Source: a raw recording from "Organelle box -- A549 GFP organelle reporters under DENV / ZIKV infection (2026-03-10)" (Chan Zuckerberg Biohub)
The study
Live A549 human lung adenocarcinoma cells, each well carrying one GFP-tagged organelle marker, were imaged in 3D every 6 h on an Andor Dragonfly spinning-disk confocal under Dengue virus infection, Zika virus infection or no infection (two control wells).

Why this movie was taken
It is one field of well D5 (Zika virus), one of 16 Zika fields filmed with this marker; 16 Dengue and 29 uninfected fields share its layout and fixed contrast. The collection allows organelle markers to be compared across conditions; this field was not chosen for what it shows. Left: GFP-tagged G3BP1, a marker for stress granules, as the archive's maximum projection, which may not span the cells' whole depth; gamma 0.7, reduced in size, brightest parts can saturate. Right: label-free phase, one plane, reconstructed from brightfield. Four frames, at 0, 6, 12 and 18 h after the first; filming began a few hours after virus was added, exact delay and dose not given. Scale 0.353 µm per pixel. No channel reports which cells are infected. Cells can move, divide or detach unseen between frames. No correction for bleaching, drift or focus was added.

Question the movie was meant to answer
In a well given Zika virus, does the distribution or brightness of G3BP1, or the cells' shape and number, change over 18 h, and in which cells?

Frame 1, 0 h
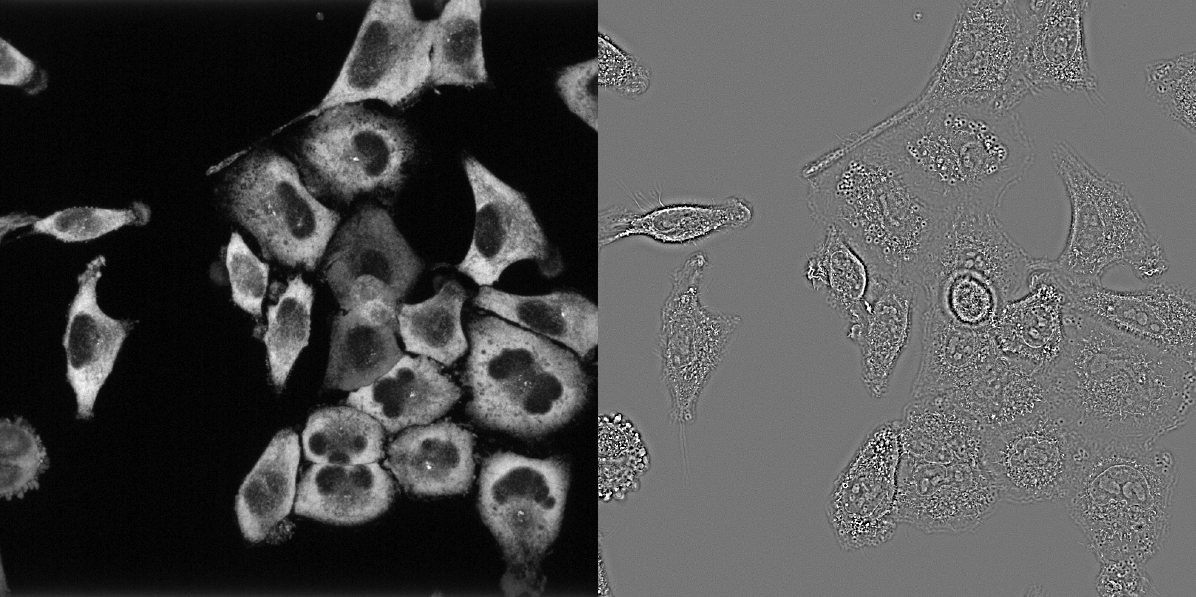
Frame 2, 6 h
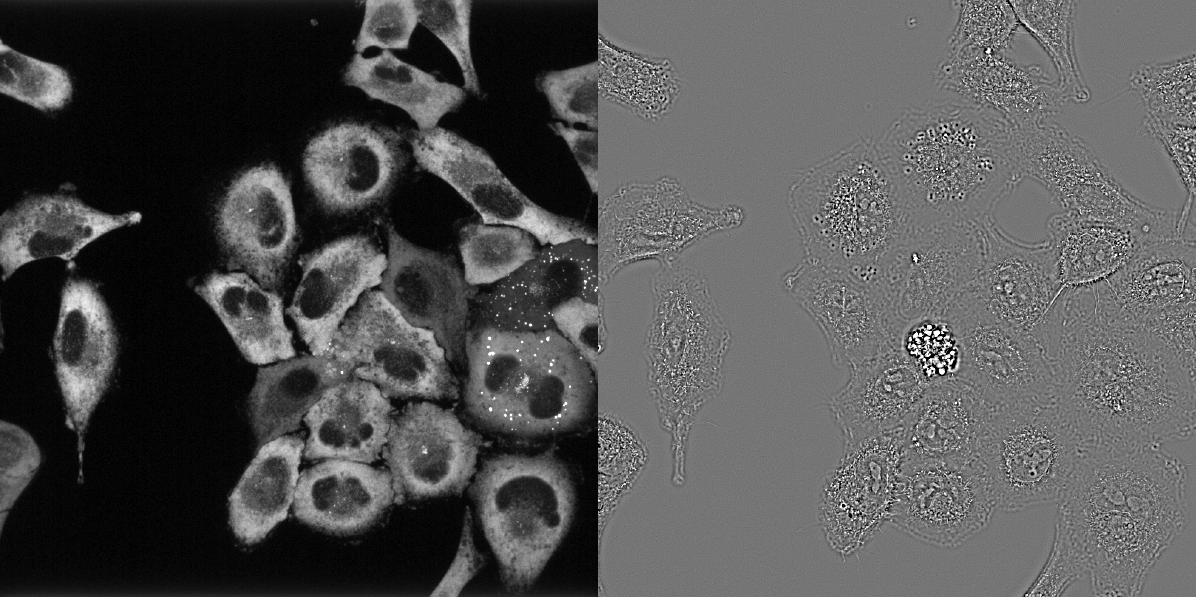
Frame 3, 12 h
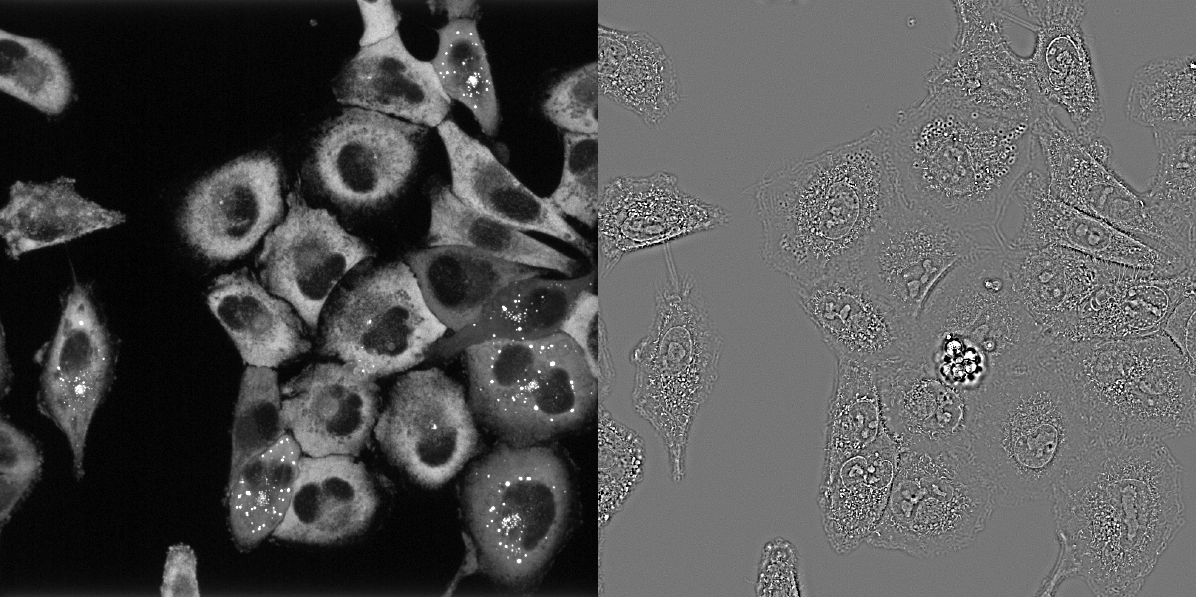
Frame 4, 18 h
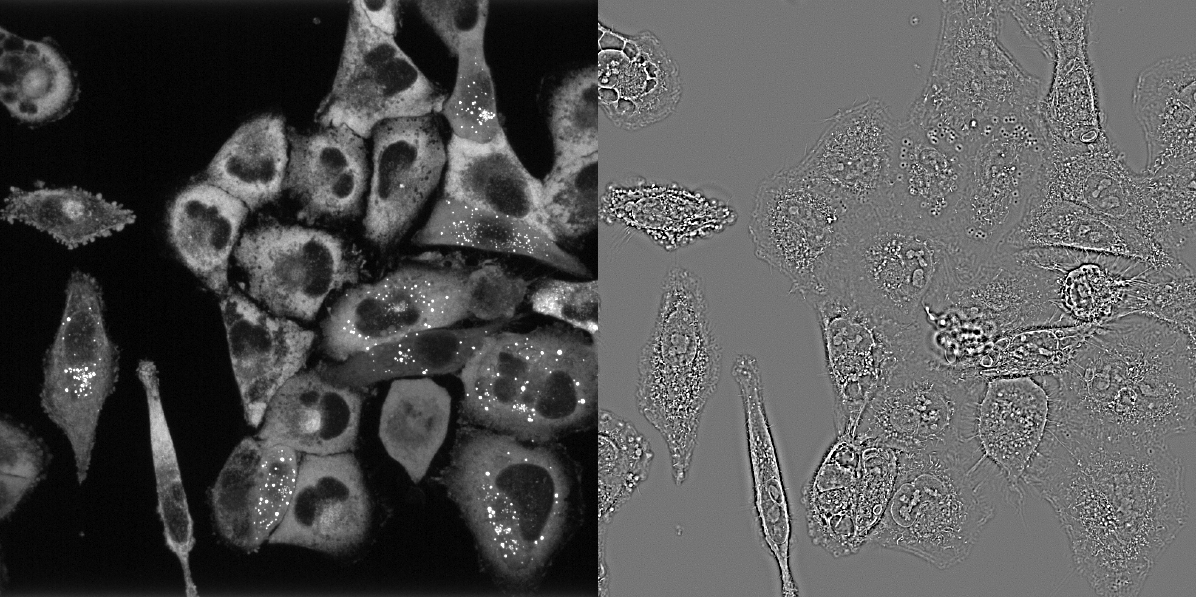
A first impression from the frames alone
Rounded juxtanuclear G3BP1-rich zones without foci, often next to an indented nucleus. Seen: several granule-free cells gain a smooth, rounded G3BP1-rich zone beside the nucleus. It is clearest at 18 h in the two lower-cluster cells. In the left-central cell the zone sits in the concavity of the nucleus at 12 and 18 h. Two cells with obvious damage at 18 h carry similar zones. Established knowledge: Zika replication membranes gather on one side of the nucleus, and G3BP1 has been found with Zika replication complexes. Inference: G3BP1 may be held in a replication compartment in cells that do not make granules, so the zone could mark infected cells better than the foci do. Thicker cytoplasm in the projection, or an ordinary centrosome/Golgi region in a lobed nucleus, could look the same.

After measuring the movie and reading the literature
G3BP1 gathers beside the nucleus without granules
In a few cells from wells given Zika or dengue virus (7 measured in three movies), the stress-granule protein G3BP1 builds up in a patch beside the nucleus that was not scored in 25 uninfected cells; it may be where the virus copies itself, but nothing here shows which cells are infected.

Two tests this idea needs could not be run: no channel marks infected cells, and none corrects for cell thickness. So the zone's cause is untested.

What is seen is narrower than the first reader wrote. G3BP1 is usually lower in the organelle-rich area beside the nucleus. In 4 of the 6 cells pointed to, that area is brighter than the cytoplasm at 18 h. In the best cell the ratio runs 0.60, 0.47, 0.89, 2.25 at 0, 6, 12 and 18 h, and in its neighbour 0.41, 0.48, 0.76, 1.55. The blebbed cell reaches 2.59 and the vacuolated cell 1.26, the latter with only a 2.5 µm core. The two other cells have round zones dimmer than cytoplasm (0.44-0.68).

Three more cells in virus wells have such zones, one in ZIKV_11 and two in DENV_14, making 7 measured cells in three of four virus-well movies. Neither of two uninfected movies shows one. With labels hidden I scored 8 of 46 virus-well crops and 0 of 25 uninfected as bright at 18 h (p = 0.044). Measurement backs only 5 of the 8: three ZIKV_11 zones read 0.79-1.00. Five against none is not significant (about 0.15, by hand), and one of the five also has granules. The link to virus wells is therefore suggestive.

Could projection produce it? Partly: overlapping layers cannot be excluded. Against this, in the best cell the zone doubles while nucleus and cytoplasm dim, and phase shows a round, granule-ringed body there at 12 h. Rounded cells elsewhere are not unusually bright, a weak test in different cells. Uninfected juxtanuclear points read 0.40-1.14, with 3 of 10 at or slightly above 1.

The likeliest cause, at about even odds, is G3BP1 held in or around a viral replication compartment. The nearest paper opened, PMC6613768, shows G3BP1 with dsRNA in fixed Zika-infected Huh7 cells, and PMC10754076 places the main compartment beside the nucleus. SARS-CoV-2 excludes G3BP1 from its organelle, so recruitment is not automatic. Damage is the main rival: three of the seven cells look unhealthy.

What is left as new is a live time order, body first and G3BP1 second, seen in one cell. The ZIKV_11 cell was already bright at 12 h, and one dengue cell carries both zone and granules, so a clean choice between the two is not supported. Staining dsRNA and NS3 after live imaging with a free red fluorophore would decide it.

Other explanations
1. Damage-linked aggregation or collapse of cytoplasm around the nucleus, about 20%. For: E, F and the ZIKV_11 cell look damaged. Against: A, B and one DENV_14 cell look spread and intact. 
2. Projection or thickness, about 12%. A maximum projection could merge a bright patch lying above or below with the juxtanuclear area, may miss depth, and no thickness channel exists; not excluded. Against: in A the zone doubles while nucleus (0.043 to 0.032) and cytoplasm fall; three fully rounded uninfected or 0 h cells and one rounded 18 h cell have medians of only 0.15-0.27. That test is weak, being in other cells; absolute zone values (0.4-0.8) overlap bright normal cytoplasm (up to 0.48), so only within-cell contrast counts. 
3. Ordinary centrosome/Golgi region, about 8% for bright zones, much likelier for the dim ones. For: same site; 3 of 10 uninfected points read 1.00-1.14, one with a bright fleck. Against: the other 7 read 0.40-0.86, none reaches 1.26 (points hand-chosen and moved to the brightest spot). 
4. Tiny unresolved granules packed together, about 10%. For: B is mottled; granule-forming cells cluster foci at the same site; DENV_14 crop 85 has both. Against: A and ZIKV_11 look smooth at this resolution. 
5. Bleaching, drift, focus, saturation: do not give a local gain; size reduction and gamma 0.7 alter contrast but not order of brightness. All measured zones except possibly the DENV_14 crop-85 core are unsaturated.

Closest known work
Nearest: PMC6613768 (opened): Zika, Huh7, fixed at 1 day; G3BP1 diffuse in mock, strongly colocalised with dsRNA in infected cells, present in replication-complex fractions. Left as new: live A549 cells, the time order in a followed cell, and zone cells beside granule cells. 
PMC10754076 (opened): live imaging of perinuclear Zika main replication compartments, also in dengue. Similar place and timing; passages read do not concern G3BP1. 
PMC5531678 (opened): Zika moves TIAR to perinuclear replication foci in Vero cells; cites Japanese encephalitis capsid sequestering G3BP1 perinuclearly. Differs: protein, fixed cells. 
PMC12282152 (opened): an arterivirus has G3BP1 at perinuclear dsRNA, asymmetric by 12 h, without true granules. Differs: virus family. 
PMC10830107 (opened): G3BP1 EXCLUDED from the SARS-CoV-2 replication organelle, a counter-example. 
PMC8857493 (opened): stress-granule signals at vesicle packets in Japanese encephalitis infection. 
PMC5225315 (opened): no G3BP result in the passages searched. 
Hou et al. 2017 (PMC5533921; not opened, known only from citations): Zika and stress-granule proteins; may already show this in A549.

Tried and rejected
An automatic blob-prominence detector fired all over normal cytoplasm in every condition and did not separate visible zones from background; its counts were discarded and give no support. Automatic nucleus finding missed or mis-centred cells, A among them, so rates are of sampled crops, not all cells. A sixth movie was refused by the limit. The sandbox listed two further movie folders I had not opened; they were not used, to keep within that limit. Whether zones mark infected cells better than foci could not be tested: nothing reports infection, and clear scattered foci were also seen only in virus wells.

